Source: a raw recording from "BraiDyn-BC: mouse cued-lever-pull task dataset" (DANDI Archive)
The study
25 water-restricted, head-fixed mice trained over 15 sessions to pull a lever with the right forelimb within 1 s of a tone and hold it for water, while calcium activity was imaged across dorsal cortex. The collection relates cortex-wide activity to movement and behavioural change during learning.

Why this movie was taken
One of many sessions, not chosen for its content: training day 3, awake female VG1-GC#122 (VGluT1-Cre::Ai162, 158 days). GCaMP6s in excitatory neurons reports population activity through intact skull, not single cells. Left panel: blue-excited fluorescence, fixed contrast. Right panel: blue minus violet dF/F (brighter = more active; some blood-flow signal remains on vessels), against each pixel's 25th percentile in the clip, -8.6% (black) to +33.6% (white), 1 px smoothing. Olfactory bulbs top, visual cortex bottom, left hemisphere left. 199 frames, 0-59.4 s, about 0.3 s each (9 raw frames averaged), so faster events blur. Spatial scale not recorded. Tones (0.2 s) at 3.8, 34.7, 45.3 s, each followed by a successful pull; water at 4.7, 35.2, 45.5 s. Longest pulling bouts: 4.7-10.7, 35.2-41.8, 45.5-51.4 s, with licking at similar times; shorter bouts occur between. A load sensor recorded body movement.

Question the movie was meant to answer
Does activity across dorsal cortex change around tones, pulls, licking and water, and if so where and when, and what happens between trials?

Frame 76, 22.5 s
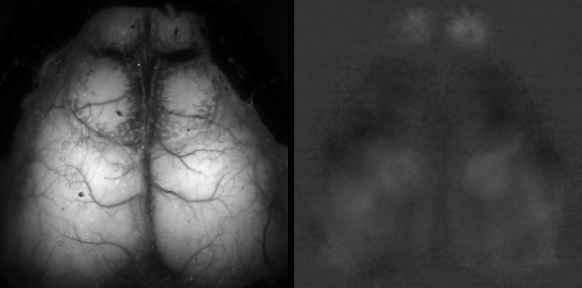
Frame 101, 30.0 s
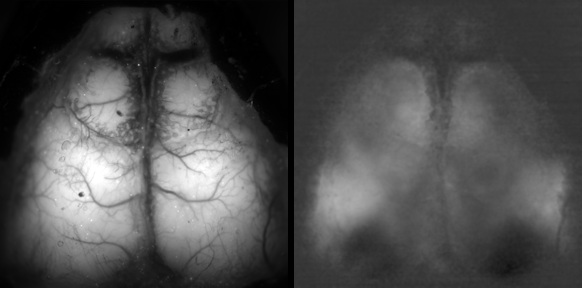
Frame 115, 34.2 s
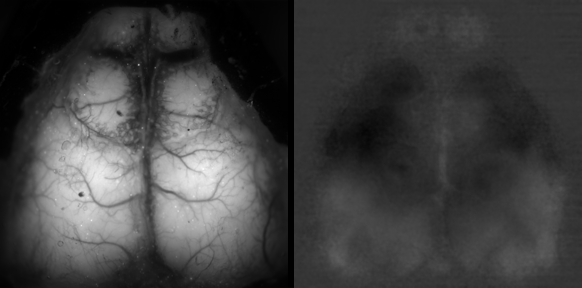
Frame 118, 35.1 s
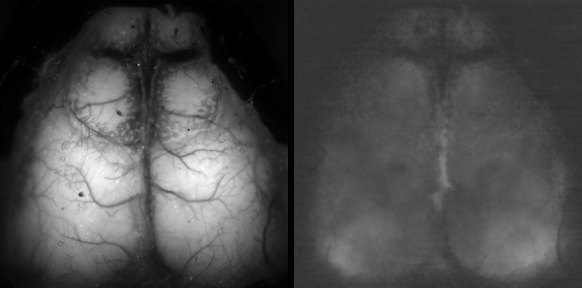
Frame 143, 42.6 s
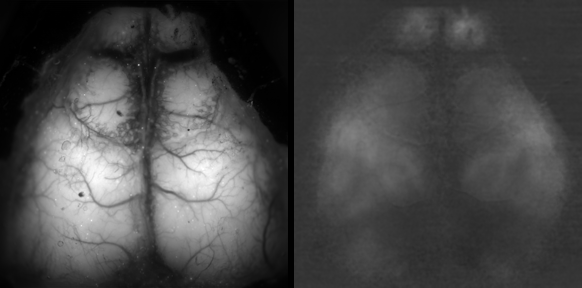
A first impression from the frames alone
Olfactory bulbs dim at cortical crests and brighten about 1 s later. The bulbs are dark at several cortical crests (3.6, 12.6, 25.2 s) and bright about 1 s later (4.8, 13.5 s). The clearest case is the peak around 32.1-32.4 s after the 31.2-31.5 s burst. The notes measured a delay near 0.9 s, with almost no correlation at zero lag. Background knowledge does not predict this order, because sniff-driven bulb input would be expected to accompany or precede arousal. A delayed change in breathing, centrifugal drive to mitral and tufted cells, or a slow vascular or movement signal are all possible (inference). The initial dimming may be a separate event from the later rise.

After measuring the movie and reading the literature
Smell centre brightens just after cortical bursts
In one-minute recordings from four awake head-fixed mice (six clips), the olfactory bulbs tended to brighten about a third of a second to a second after bursts over the dorsal cortex (64 of 76 bursts), but the cause, and whether breathing is involved, was not measured.

What could not be tested comes first: there is no nasal airflow, GFP control or direct violet trace, so the cause stays open.

The olfactory bulbs, the first brain station for smell, lie in view in front of the cortex. In six one-minute clips from four mice they were brighter 0.6-1.2 s after a cortical crest than around it at 64 of 76 crests, 52 of 62 without the main clip. By cross-correlation the bulb was later than the cortex in 6 of 6 clips, by 0.3-0.9 s. The clearest case is the reader's: cortex reaches 19.5% at 31.2 s and the bulbs 9.7% at 32.4 s. Removing it leaves the lag.

Several measurements limit the claim. The coupling is loose: in the main clip only 5 of 10 large bulb peaks follow a cortical crest, 32 of 47 overall. The crest-triggered rise is borderline in each of the other five clips alone (p 0.038-0.055). The absence of simultaneous correlation is special to the main clip; elsewhere it is 0.15-0.62, and most other clips fit slow summation as well as a delay.

The dimming does not generalise. It is nominally significant in the main clip (p 0.027) and in none of the other five, and much of it follows from the cortical lull before a burst.

The signal is probably neural, but not purely so. Uncorrected blue fluorescence shows the lag in 6 of 6 clips, with the crest sign at 57 of 76. An indirect slope test leaves little violet signal in four clips, but points to a vascular share in #105 and perhaps #48. Image shifts are tiny, though correlated with the bulb in #105 and #48. Averaging to 0.3 s cannot make a 0.6-0.9 s lag.

Of four cortical zones, a medial one, probably limb and trunk somatosensory cortex, predicts the bulb best in 6 of 6 clips. It does not itself lag the cortex, so I drop the idea of a wave ending in the bulb.

Breathing that changes with or after the burst is my preferred driver (0.5, inference): sniffing without odour raises bulb fluorescence in output neurons and in feedback axons. Central feedback is a real rival. Crests without pull or lick show the rise at 18 of 24, but only 1 of 2 in the main clip.

The nearest paper is the source itself, which says bulb traces match pupil dilation in one session. What remains new is the measured lag, at rest and in task. Nostril tracking in the existing videos, with airflow and GFP controls, would decide it.

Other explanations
1. Central feedback or neuromodulation without breathing change (0.25): AON axons give large bulb signals and respond to neuromodulatory-centre stimulation; their labelling here is assumed. Not separable.
2. Blood flow/oxygenation (main cause 0.15; partial share likely). AGAINST: blue alone lags in 6 of 6 clips; bulb R-versus-blue slope matches equally dim cortical edge in four clips (0.80 v 0.79, 0.55 v 0.54, 0.62 v 0.61, 0.41 v 0.43). FOR: #105 0.82 v 0.64 and #48 0.64 v 0.58 suggest violet falls as the bulb rises; implied violet correlates -0.64 to -0.92 with the bulb signal, although subtraction errors would also produce such a sign; #105 blue alone rises at only 8 of 14 crests.
3. Image motion (0.05): r 0.19 in main, but 0.68 in #105 and 0.61 in #48, and -0.63 on the other axis in #52, at 0.06 px SD or less.
4. Slow summation rather than a pure delay (0.5 that this describes most clips): filter weights begin at lag 0 in four of the other five clips; main has none at zero and its largest at 0.9 s. This is compatible with either driver.
5. Separate inhibition at the crest (0.05): one clip only.

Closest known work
PMC12307678 (passages opened), nearest: same dataset, bulb trace resembles pupil dilation around pulls. Left as new: the measured 0.3-0.9 s lag behind cortical bursts, its presence at rest, and the tie to a medial somatosensory zone.
PMC4080262 (passages opened): dorsal-bulb AON feedback axons activated by odour-free sniff bouts and stronger in wakefulness; no cortex imaged.
PMC3610170 (passages opened): awake bulb output-neuron fluorescence fluctuates globally with sniffing; no cortex.
PMC6893036 (passages opened): locomotion raises breathing and oxygenation in cortex and bulb; oxygen, not calcium; supports a partial vascular rival.
PMC7378796 (search result only, not opened): sniff-locking depends on brain state.

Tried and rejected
Dimming as a general event (significant in 0 of 5 other clips). Rise created by violet subtraction (blue alone lags in 6 of 6 clips). One-event explanation (lag survives removal of 30-33 s). Front-to-back cortical sequence ending in the bulb, my earlier reading: dropped, medial zone does not lag mean cortex. Fixed 0.9 s delay with zero simultaneous correlation: main clip only.
PROCESSING: averaging 9 raw frames (0.3 s) limits lags to about one bin, so a 0.3 s lag (#122 rest) is marginal, but it acts equally on bulb and cortex and cannot create 0.6-0.9 s. Percentile baseline and dim-pixel damping scale the bulb but do not shift time. Choosing crests makes cortex look sharp; the cross-correlation does not depend on crests. Each clip is one minute of a longer session, so the rate over whole sessions is unknown. Searches showed no direct report in titles and openings.

